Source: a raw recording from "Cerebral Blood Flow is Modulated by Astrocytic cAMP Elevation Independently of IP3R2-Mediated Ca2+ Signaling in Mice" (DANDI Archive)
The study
The authors ask whether raising cAMP in mouse cortical astrocytes changes blood vessel diameter, and whether this needs calcium release through the IP3 receptor type 2 (IP3R2). A bacterial enzyme that makes cAMP under blue light (bPAC) was expressed in astrocytes by AAV.

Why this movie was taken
It is one of many recordings comparing IP3R2 knockout and wild-type mice; nobody chose it for what it shows, and it may be uneventful. An awake female IP3R2 knockout, about 14 weeks old, with bPAC in astrocytes was given a 1 s blue-light pulse. Somatosensory cortex is seen from above with a one-photon macroscope. Left: fluorescence of a red astrocytic calcium indicator, brighter as calcium rises; vessels are dark, single cells are not resolved. Right: smoothed change from the first 14 s, -20% (black) to +20% (white), mid-grey none. Blue light is on from 14.2 to 15.2 s; the even flash then is light leaking into the camera. The excerpt runs 0 to 89.4 s, 150 frames about 0.6 s apart, each averaging three raw frames. Motion and bleaching are not corrected; blood volume, movement and bleaching also change brightness. Scale not recorded; orientation may be rotated or mirrored.

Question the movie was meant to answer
In a mouse lacking IP3R2, does astrocyte calcium signal or vessel appearance change after the blue-light pulse, and if so when and where?

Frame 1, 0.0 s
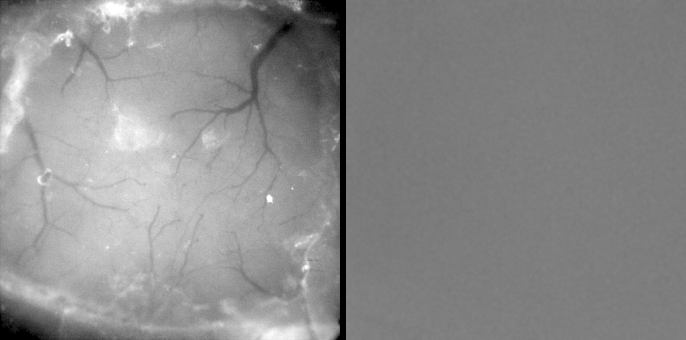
Astrocytes across this patch of somatosensory cortex are at rest, before any blue light. Their fine processes fill the tissue between neurons, and their endfeet wrap vessels that dive from the surface. The calcium indicator therefore gives a pooled, diffuse glow from many cells, while surface vessels stand out dark because blood lacks the indicator and absorbs light. The broad, dark branching trunk is probably a vein, though the frame cannot settle that. The brighter central patches may reflect denser indicator expression; baseline brightness alone does not mean high calcium.

In wild-type astrocytes, transmitters such as noradrenaline act through Gq receptors to make IP3, which opens IP3R2 on the endoplasmic reticulum and releases calcium. This mouse lacks that channel, so large store-driven rises should be blunted, although other work shows that smaller signals persist, probably by entry across the plasma membrane. Blue light will make bPAC convert ATP into cAMP, bypassing receptors. The test is whether cAMP can still alter calcium or vessel calibre without IP3R2.

For now, the change map is almost uniformly mid-grey, including over the vessels, so the tissue sits near its baseline average with no local calcium event or vessel change evident.

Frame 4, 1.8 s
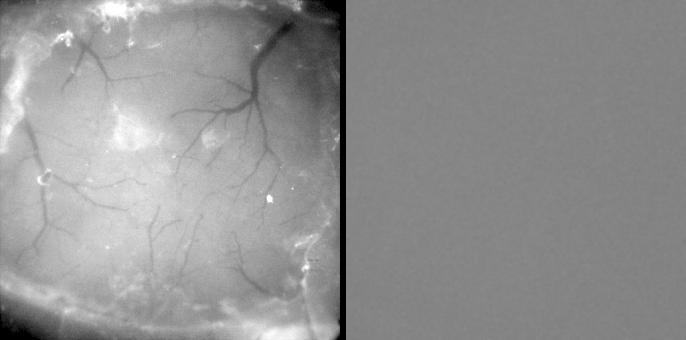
The astrocytes remain at rest: no patch of cortex shows a calcium rise of its own, and the surface vessels keep the same course and apparent width. The whole field brightens by about 1.4% from its low at 0.0 s, ending roughly 0.8% above the baseline average, almost evenly over tissue and vessels and less in the dark corners.

An astrocyte calcium signal would be expected to start in a patch or follow tissue territories, so this evenness argues against one. A small flicker in illumination or detection fits. A field-wide fall in blood volume, perhaps linked to arousal in this awake animal, fits too, because the vessels look very slightly paler at 1.2 to 1.8 s, whereas pure flicker would leave their contrast unchanged. That vessel change is too small to decide. With bPAC not yet activated by blue light, the brightening is not a response to the pulse, and it shows that a later uniform change of about this size would be weak evidence for a cAMP effect.

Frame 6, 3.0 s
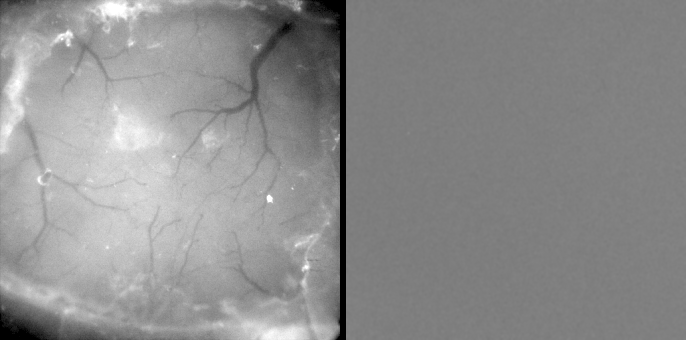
The astrocytes stay at rest, and the field-wide brightening present at 1.8 s has faded: the change map returns to about its baseline mid-grey by 3.0 s, as evenly over vessels and window margin as over cortex. A shift that reverses within about a second is not slow bleaching. It also fits poorly with an astrocyte calcium rise, which in other work usually takes several seconds to build and decay.

The surface vessels keep their course and apparent width, but their contrast deepens very slightly as the field dims, the opposite of what happened during the brightening. A small swing in blood volume could link the two, although flicker in illumination or detection remains possible because the vessel change is close to the noise. The brain does not measurably shift sideways. With bPAC still unlit, this remains baseline: without IP3R2, the pooled astrocyte signal is quiet over these few seconds.

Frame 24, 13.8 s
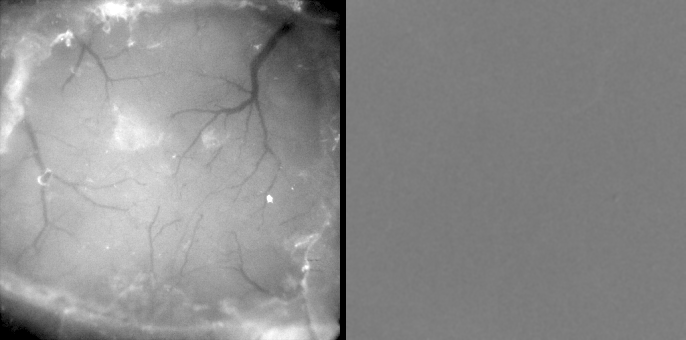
The astrocytes reach the end of the pre-light period without a clear calcium event. Field-wide brightness wanders by about one percent, peaking near 4.2 and 7.8 s and lowest at 9.6 s, evenly over the cortex. The surface vessels tend to look paler at the peaks and darker at the troughs, most clearly at 7.2 to 7.8 and 9.0 to 9.6 s, so slow swings in blood volume, probably spontaneous vasomotion or arousal, explain at least part of this wandering. Flicker in illumination may add to it. Because the map's reference is the average of this same period, near-zero change is partly built in. The informative part is that no patch of cortex departs from its neighbours, though brief signals in single astrocytes or endfeet would be lost in the pooled glow.

At 13.8 s a very faint bright trace follows the large trunk and, less visibly, several other vessels. Their widths look unchanged and the brain has not measurably shifted, so slightly less blood in the vessels fits better than movement. bPAC is still unlit, so later traces this faint would not show a cAMP effect on vessel calibre.

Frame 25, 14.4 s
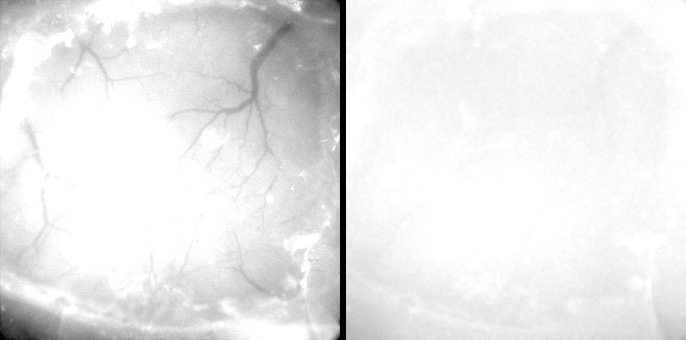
Blue light now reaches the cortex, so bPAC in the astrocytes should be starting to convert ATP into cAMP, a step the movie cannot show. The abrupt brightening within one frame is mostly blue light entering the camera, not calcium: it covers vessels and window margin as well as cortex, pushing the map close to or past its +20% limit. It is strongest over the central cortex, which saturates and hides the fine vessels there. That pattern probably reflects the illumination beam and says nothing about where astrocytes respond.

The large trunk and its branches, still visible outside the glare, keep their course and apparent width. A calibre change is hardly expected this soon, since cAMP must first accumulate and act on the vessel wall. Any astrocyte calcium change is masked until the light goes off. Even then, a brief residual brightening would need care, because blue light alone can transiently brighten some red calcium indicators.

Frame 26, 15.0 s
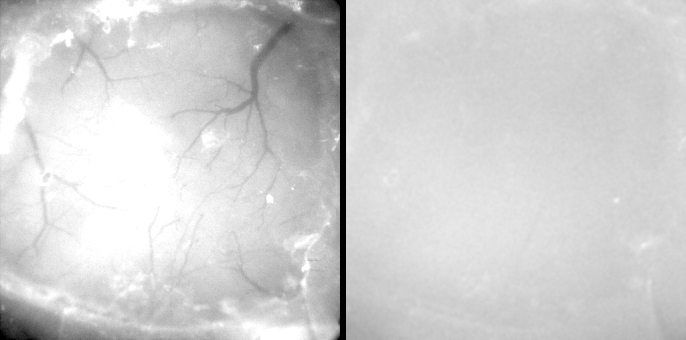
The astrocytes are coming to the end of their blue-light pulse, and bPAC has probably begun raising cAMP. In neurons, a cAMP-gated current peaked about 1.2 s after the start of a 50 ms bPAC pulse and took about 10 s to fall by half (PMC8522238), so cAMP here probably outlasts the light. The brightness drops across cortex, vessels and window margin together, leaving the map at roughly two-thirds of its upper limit. The likeliest reason is that the frame's three-image average mixes lit and unlit images; it should not be read as calcium decaying in astrocytes. Any calcium change beneath the remaining leak is still hidden.

Fine vessels at the edges of the bright central area reappear as glare recedes, which is regained contrast rather than dilation. The large trunk keeps its apparent width, and the map shows no outline along it. The few brighter specks sit on already bright structures and near the margin, so they give no evidence of an astrocyte response.

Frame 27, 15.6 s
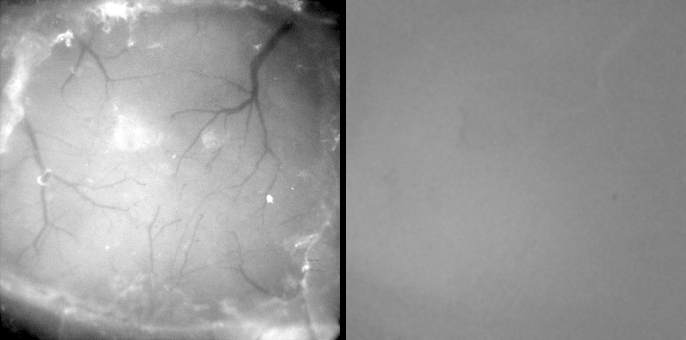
The astrocytes are now back in the dark, but the cAMP made by bPAC is probably still building up. With the glare gone, cortex over the centre and lower left sits about four to five percent above baseline, grading smoothly to almost nothing beside the large trunk. This image begins after the light is off, so leaked light is unlikely. The pattern resembles both the earlier glare and the resting brightness of the indicator, so blue-light photoactivation of the red indicator and an early calcium rise in astrocytes without IP3R2 are both possible; the time course should help.

The large trunk and other vessels away from the brightest cortex look paler, losing roughly six percent of their contrast. The tissue beside the trunk has brightened by less than half a percent, too little for an added glow to explain this. Slightly less blood in these vessels could do it, and so could slight refocusing, because small bright specks also lose contrast. The compact bright spot and central patch brighten less than their surroundings, probably because part of their light does not come from the indicator. The trunk's width is visibly unchanged, so neither constriction nor dilation is established.

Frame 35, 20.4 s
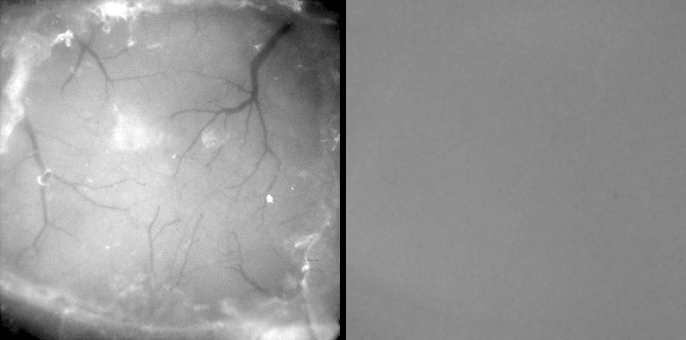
The astrocytes' signal keeps rising in the dark before it fades. Centre and lower-left cortex climb from about four to five percent above baseline at 15.6 s to about five to six percent at 16.8 to 17.4 s, then decline; at 20.4 s they are still about two to three percent up, while cortex beside the large trunk is near one percent. The extra rise is small here, but the same late rise appears in another recording of this mouse, two other knockouts and one wild type. Photoactivated indicator should only decay once the light stops, in purified R-GECO1 with a half-life below 1 s (PMC3586699), although the indicator used here is not named. Photoactivation may contribute at first, but a slower process is needed, and calcium entering astrocytes without IP3R2 is a reasonable candidate.

From 16.2 to about 18.0 s, the branching vessel opposite the trunk darkens, its contrast deepening by about ten percent, then recovers. It had not done so at 15.6 s, when the tissue was already bright, so tissue brightening alone does not explain it, and the brain barely shifted. A brief rise in its blood content fits; its width stays within about two percent of baseline, so dilation is unproven. cAMP could drive this, but blue light alone can dilate cortical arterioles without raising astrocyte calcium (PMC5290324).

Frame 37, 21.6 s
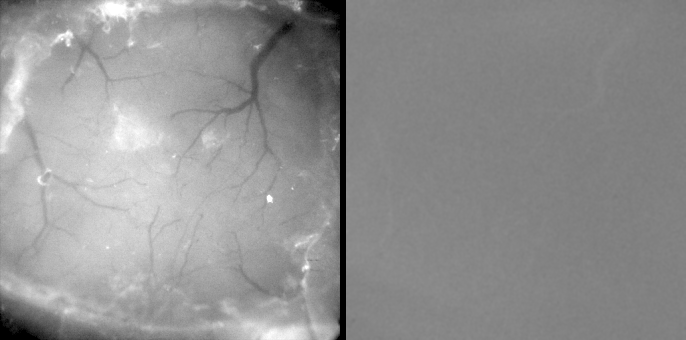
The astrocytes settle toward baseline: by 21.6 s the last of the post-light brightening is about half a percent in the central cortex and a little over one percent in the lower-left cortex, with none left beside the large trunk. No other patch shows a calcium rise. The tail keeps to the region that brightened after the pulse, so it is the end of the same event, whether astrocyte calcium is being cleared or the light-exposed indicator is recovering. cAMP may still be raised, since the indicator does not report it.

A very faint bright trace, already present along the large trunk by 20.4 s, strengthens by 21.6 s and also appears along the branching vessel opposite, which had looked darker at 16.2 to 18.0 s. Slightly less blood in both vessels could lighten them, as could a slight change in focus; a sideways shift is not evident. Neither vessel visibly changes width. The trunk trace lasts several frames but is weak, so it would need to grow, with measurable narrowing, to count as constriction.

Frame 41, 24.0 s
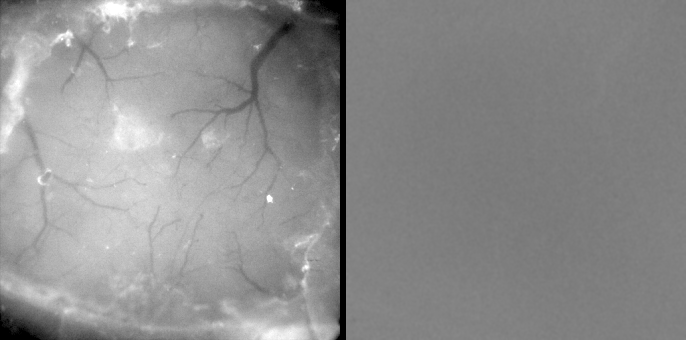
The astrocytes are back at baseline and stay quiet: about nine seconds after the light, no patch of cortex shows a calcium rise. By 24.0 s the central cortex is, if anything, just under one percent below its baseline. More blood in the capillaries, slight bleaching or a small fall in calcium could each do this, but the dip is no larger than the pre-light fluctuations.

The surface vessels, meanwhile, all become paler. From about 21 to 23 s the trunk, its branches and the vessel opposite lose roughly four to nine percent of their contrast, most visibly along the trunk, and the traces then fade, with the trunk's barely visible at 24.0 s. Their widths stay within about two percent of baseline and the brain does not measurably shift, while small bright specks away from vessels lose much less contrast, so refocusing is unlikely to explain most of it. A brief fall in blood content after the earlier darkening fits best. It reverses within seconds, so a sustained constriction driven by cAMP is not supported so far.

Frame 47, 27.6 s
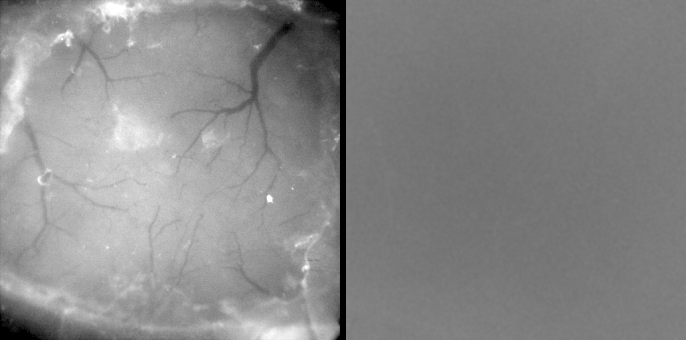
The astrocytes still show no calcium rise, and the slight central dip noted at 24.0 s deepens. The central cortex falls to about one and a half to two percent below baseline from 26.4 to 27.6 s, while the margin is closer to zero. That gradient says little by itself, because a uniform fractional loss also looks smaller where the raw image is dim. More blood in the capillary bed could absorb light and dim the cortex; a modest fall in astrocyte calcium or bleaching of the indicator could do the same. The fall is faster than the slow pre-light drift, so steady bleaching by the imaging light is unlikely to explain it alone, though the blue pulse may have bleached some indicator beneath the earlier brightening.

The large trunk's faint trace lingers to about 25.8 s and is lost by 26.4 s. At 27.6 s a similar light trace follows the vessel on the opposite side, without visible narrowing or a measurable shift of the brain. Slightly less blood in that vessel could explain it, but in a single frame no calibre response to cAMP is established.

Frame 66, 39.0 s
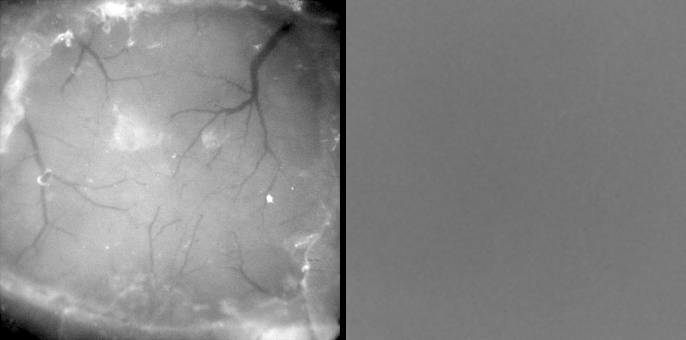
The astrocytes show no calcium rise through 39.0 s, nearly 24 s after the light. The dip instead deepens and then levels off: the central cortex recovers to about one percent below baseline at 28.8 s, falls to about two and a half percent below at 33.0 to 33.6 s, and stays near two percent below to 39.0 s. A fall that slows within about 18 s of the light does not look like steady bleaching by the imaging light. Loss of some indicator to the blue pulse, extra blood in the capillary bed or a modest fall in resting calcium could each contribute, and no separate patch stands out to choose between them.

At 28.2 to 28.8 s the trunk, the vessel opposite and smaller vessels lighten together as the cortex brightens, which fits blood briefly leaving all of them; small bright specks keep their contrast, so refocusing is unlikely. The trace on the vessel opposite then comes and goes, faintly visible at 31.2 and 35.4 s. Brief fluctuations in vessel tone could explain this. Neither this vessel nor the trunk visibly changes width, so a sustained vascular response to cAMP remains unsupported.

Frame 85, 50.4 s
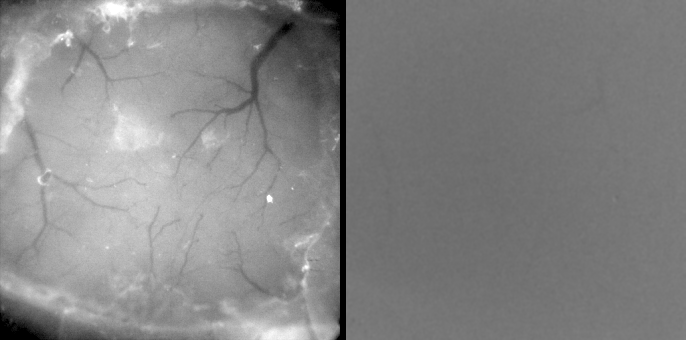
The astrocytes still show no calcium rise 35 s after the light, but vessel contrast now fluctuates in both directions. The large trunk and its branches look lighter on the map at 42.0 to 42.6 s and only faintly so at 46.8 s. The trunk and the vessel opposite look slightly darker at 45.0 s and again at 50.4 s, when surface vessels deepen in contrast together by roughly five to ten percent.

The cortex varies in step: the centre is about one percent below baseline at 42.6 s, nearly three percent below at 45.6 s, back near one percent at 46.8 s, and about two and a half percent below at 50.4 s. Blood content falling and rising every few seconds links these changes, probably through spontaneous vasomotion or arousal. Movement is a poor explanation: the brain shifts sideways by only about one percent of the trunk's width or less, and small bright specks hold their contrast. The recoveries also show that bleaching is not the sole cause of the dip, although it may underlie its persistence.

No vessel visibly changes width, and alternating traces do not suggest a sustained cAMP response.

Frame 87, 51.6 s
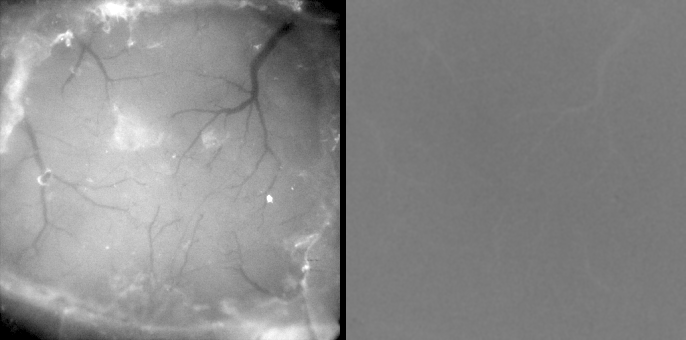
The surface vessels lighten together across the cortex: the faint darkening of the trunk at 50.4 s is gone by 51.0 s, and by 51.6 s a light trace follows the trunk and its branches, the vessel opposite and several smaller vessels. Vessel contrast swings by more than ten percent within about 1.2 s, yet no vessel visibly narrows.

The cortex brightens by roughly one percent at the same time, its centre still about one and a half percent below baseline. Less blood in vessels and tissue together would do both, so a brief network-wide fall in blood content, perhaps with arousal, is the best explanation. Movement or refocusing fits less well: the brain does not measurably shift, and small bright specks keep their contrast, whereas blurring would weaken specks and vessels alike. A slowly building, cAMP-driven constriction would not be expected to switch on this abruptly 36 s after the light, though persistence would make one more credible.

With no separate patch, the cortical brightening does not indicate an astrocyte calcium rise.

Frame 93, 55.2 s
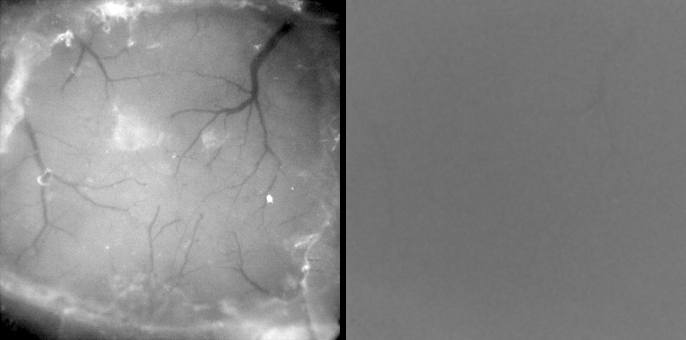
The surface vessels swing from lighter to darker than baseline over about three seconds, and the cortex dims with them. The light trace on the trunk persists at 52.2 s and fades through 52.8 to 53.4 s. A dark trace then follows the vessel near the window margin opposite the trunk at 54.6 s, and the trunk and its upper branches by 55.2 s. The central cortex falls from about half a percent below baseline at 52.2 s to roughly two and a half percent below it.

Dimming of tissue and vessels together fits rising blood content, probably spontaneous or arousal-linked, and reverses the fall seen at 51.6 s. The brain does not shift measurably and small bright specks keep their contrast, so movement or refocusing is unlikely to explain it. No vessel visibly widens: widths stay within about two percent of baseline.

The quick return also argues against the lightening being a sustained, cAMP-driven constriction. The astrocytes show no calcium rise, and a dip this broad cannot be assigned to falling calcium.

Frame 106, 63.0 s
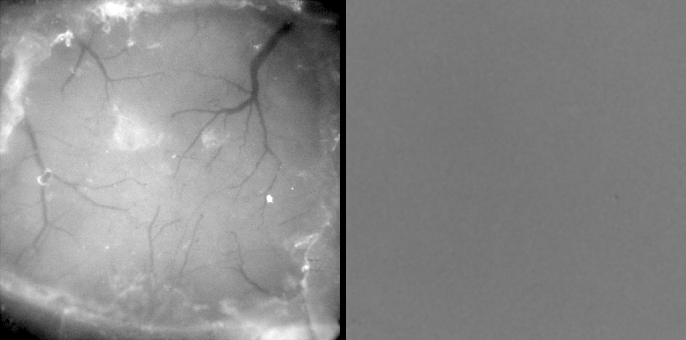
The surface vessels settle after the swing that darkened them at 55.2 s, and the astrocytes show no calcium rise through 63.0 s, nearly 48 s after the light. The trunk is still slightly dark at 55.8 s and back to baseline by 56.4 s. Only a very faint light trace appears there at 60.6 s, and it is lost by 61.8 s. No vessel visibly changes width, so the darkening did not develop into a sustained dilation.

The cortex bottoms out at 55.8 s, with the centre nearly three percent below baseline, and recovers to about one and a half percent below by 57.0 s, as the vessels lose their darkness. It then dims to about two and a half percent below at 62.4 s before returning to about one and a half percent below at 63.0 s. Bleaching would not reverse like this, so fluctuating blood volume, with perhaps some illumination change, probably explains most of it. A slow bleaching component may remain. The small dark mark at the compact bright spot at 63.0 s reflects a shift far smaller than any vessel's width. Neither signal shows a delayed response to cAMP.

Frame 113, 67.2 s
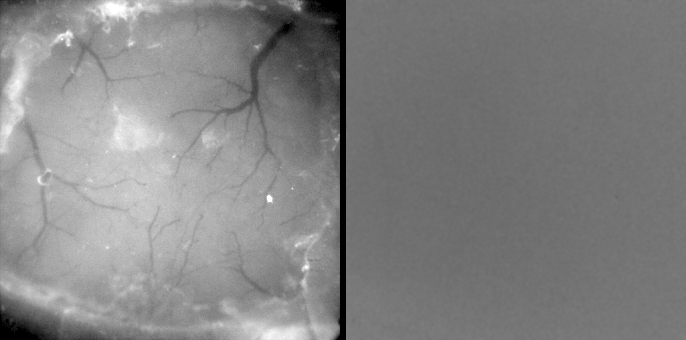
The astrocytes still show no calcium rise 52 s after the light. Instead, the cortex dims again: the centre is about one percent below baseline at 63.6 s, holds between about one and a half and two percent below through 66.6 s, and drops to nearly three percent below at 67.2 s, less so at the lower margin.

This time the surface vessels take only a small part. The trunk lightens very faintly at 66.0 s and loses that by 67.2 s, when the opposite vessel is at most very faintly darker. More blood in the capillary bed could dim tissue without clearly marking large vessels, so another slow, spontaneous blood-volume swing is plausible. A small fall in astrocyte calcium or a change in illumination would look much the same, and bleaching may deepen each trough but would not produce the recovery before it. Neither vessel visibly changes width, and dips like this have recurred since the light, so this one is not evidence of a delayed cAMP response.

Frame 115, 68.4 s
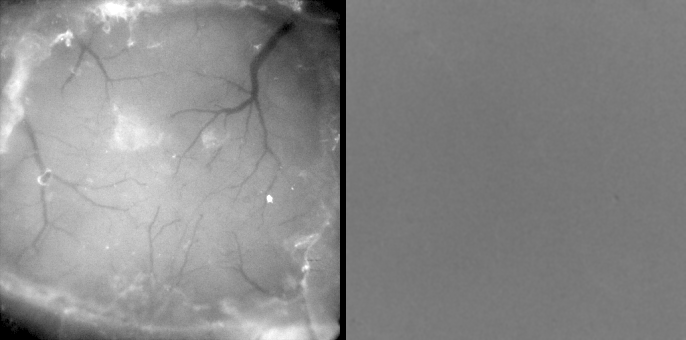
The cortex starts to recover from the dip that reached its low at 67.2 s, and the astrocytes show no local calcium rise 53 s after the light. Signal barely changes by 67.8 s, then rises by roughly one percent across the whole field by 68.4 s, leaving the centre about one and a half percent below baseline.

Blood leaving the capillary bed could lift the tissue signal this way, continuing the slow swings seen since the light. But most of the step falls within about 0.6 s and reaches parts of the margin too, so an illumination change may contribute. Movement is a weaker explanation: the small dark mark at the compact bright spot reflects a sideways shift of only about half a percent of the trunk's width, too little to brighten the whole field.

The faint darkening of the vessel opposite the trunk is gone, and a very faint light trace marks another small vessel near that margin, while the trunk carries none that is clear. No vessel visibly changes width, so this gives no evidence of a delayed, cAMP-driven constriction.

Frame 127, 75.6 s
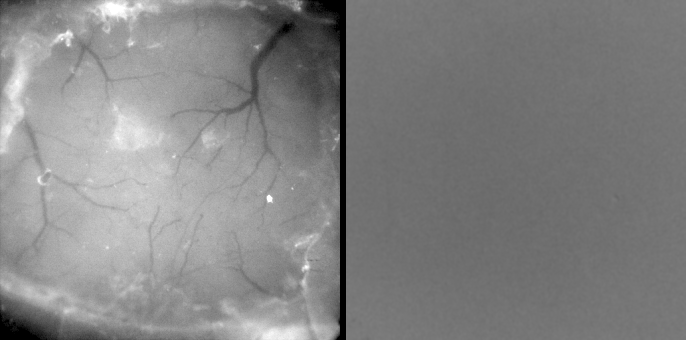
The astrocytes stay quiet through 75.6 s, 60 s after the light: no patch of cortex shows a calcium rise, and the recovery that began at 68.4 s does not hold. The central cortex dims to about two and a half percent below baseline at 71.4 s, partly recovers to under two percent below at 73.2 s, then sinks to nearly three percent below at 75.6 s, less so at the margin.

These swings are no larger than earlier ones, so spontaneous blood-volume changes over a slow bleaching component probably still explain them, although a small fall in resting calcium cannot be separated.

The surface vessels carry no clear trace and keep their apparent width, so no delayed response to cAMP is evident. The compact bright spot shows a small paired light and dark mark in several frames. That pairing indicates a tiny sideways shift of the brain, about half a percent of the trunk's width; such a small, sharp object reveals it, but it is too small to make the broader vessel traces.

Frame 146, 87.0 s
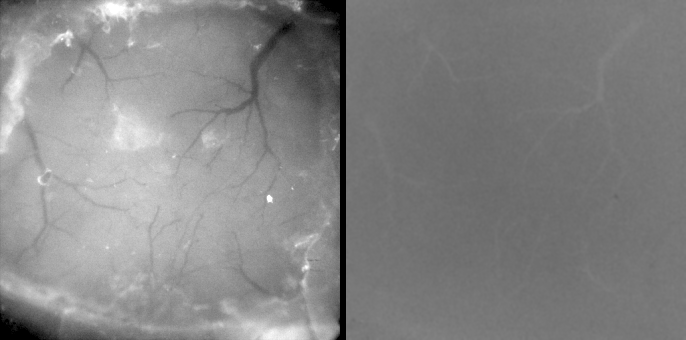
The surface vessels lighten together again, while the astrocytes show no calcium rise 72 s after the light. The vessel opposite the trunk and small vessels near that margin turn slightly lighter from about 78.6 s, and a weaker lightening remains in several of them at 81.6 s. By 84.0 to 84.6 s the trace also touches the trunk and its branches, and at 86.4 to 87.0 s it follows nearly every surface vessel, the strongest such pattern of the recording, with contrast reduced by about eight to thirteen percent in several vessels.

This build-up over several seconds fits a spreading fall in the vessels' blood content, probably spontaneous vasomotion or arousal. No vessel visibly narrows. Small bright specks lose only about two percent of their contrast, so slight refocusing may add to the change but cannot make most of it, because blurring would weaken specks and vessels alike.

The cortex does not brighten as blood leaving it would predict. Its centre is about three percent below baseline by 83 s and nearly four percent below at 86.4 s, before recovering by about one percent at 87.0 s, so tissue and surface vessels are not simply in step here. A delayed cAMP-driven constriction would need the traces to persist with measurable narrowing.

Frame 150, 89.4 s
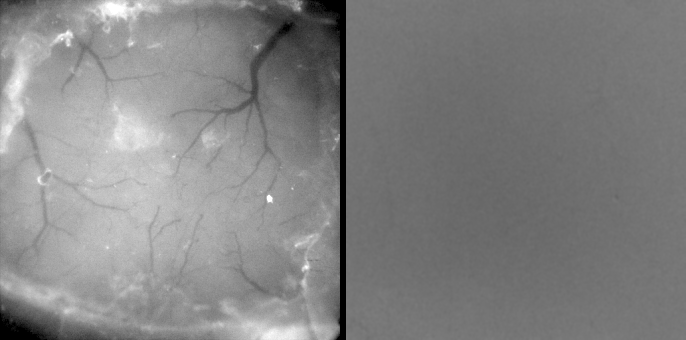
The surface vessels lose their lightening within about two seconds, so the build-up seen by 87.0 s was not the start of a sustained, cAMP-driven constriction. The traces are weaker by 87.6 s, nearly gone by 88.2 s and absent from the trunk by 88.8 s. At 89.4 s both the trunk and the vessel opposite are very faintly darker than baseline. No vessel visibly changes width, so the reversal fits spontaneous vasomotion, with blood returning to the vessels.

The central cortex comes back to about two percent below baseline by 88.8 s, then dims to about three percent below as the vessels darken, with no local astrocyte calcium rise 74 s after the light. The swings probably reflect blood volume over slow bleaching.

Across the recording, the changes that follow the pulse directly are the brightening that peaks about two seconds after light-off and the brief darkening of the vessel opposite the trunk during it. Calcium entry into astrocytes could contribute to the first and extra blood in that vessel to the second, but neither cause is proved. Without IP3R2, no later calcium or sustained calibre response is evident, but small or single-cell signals could be missed.

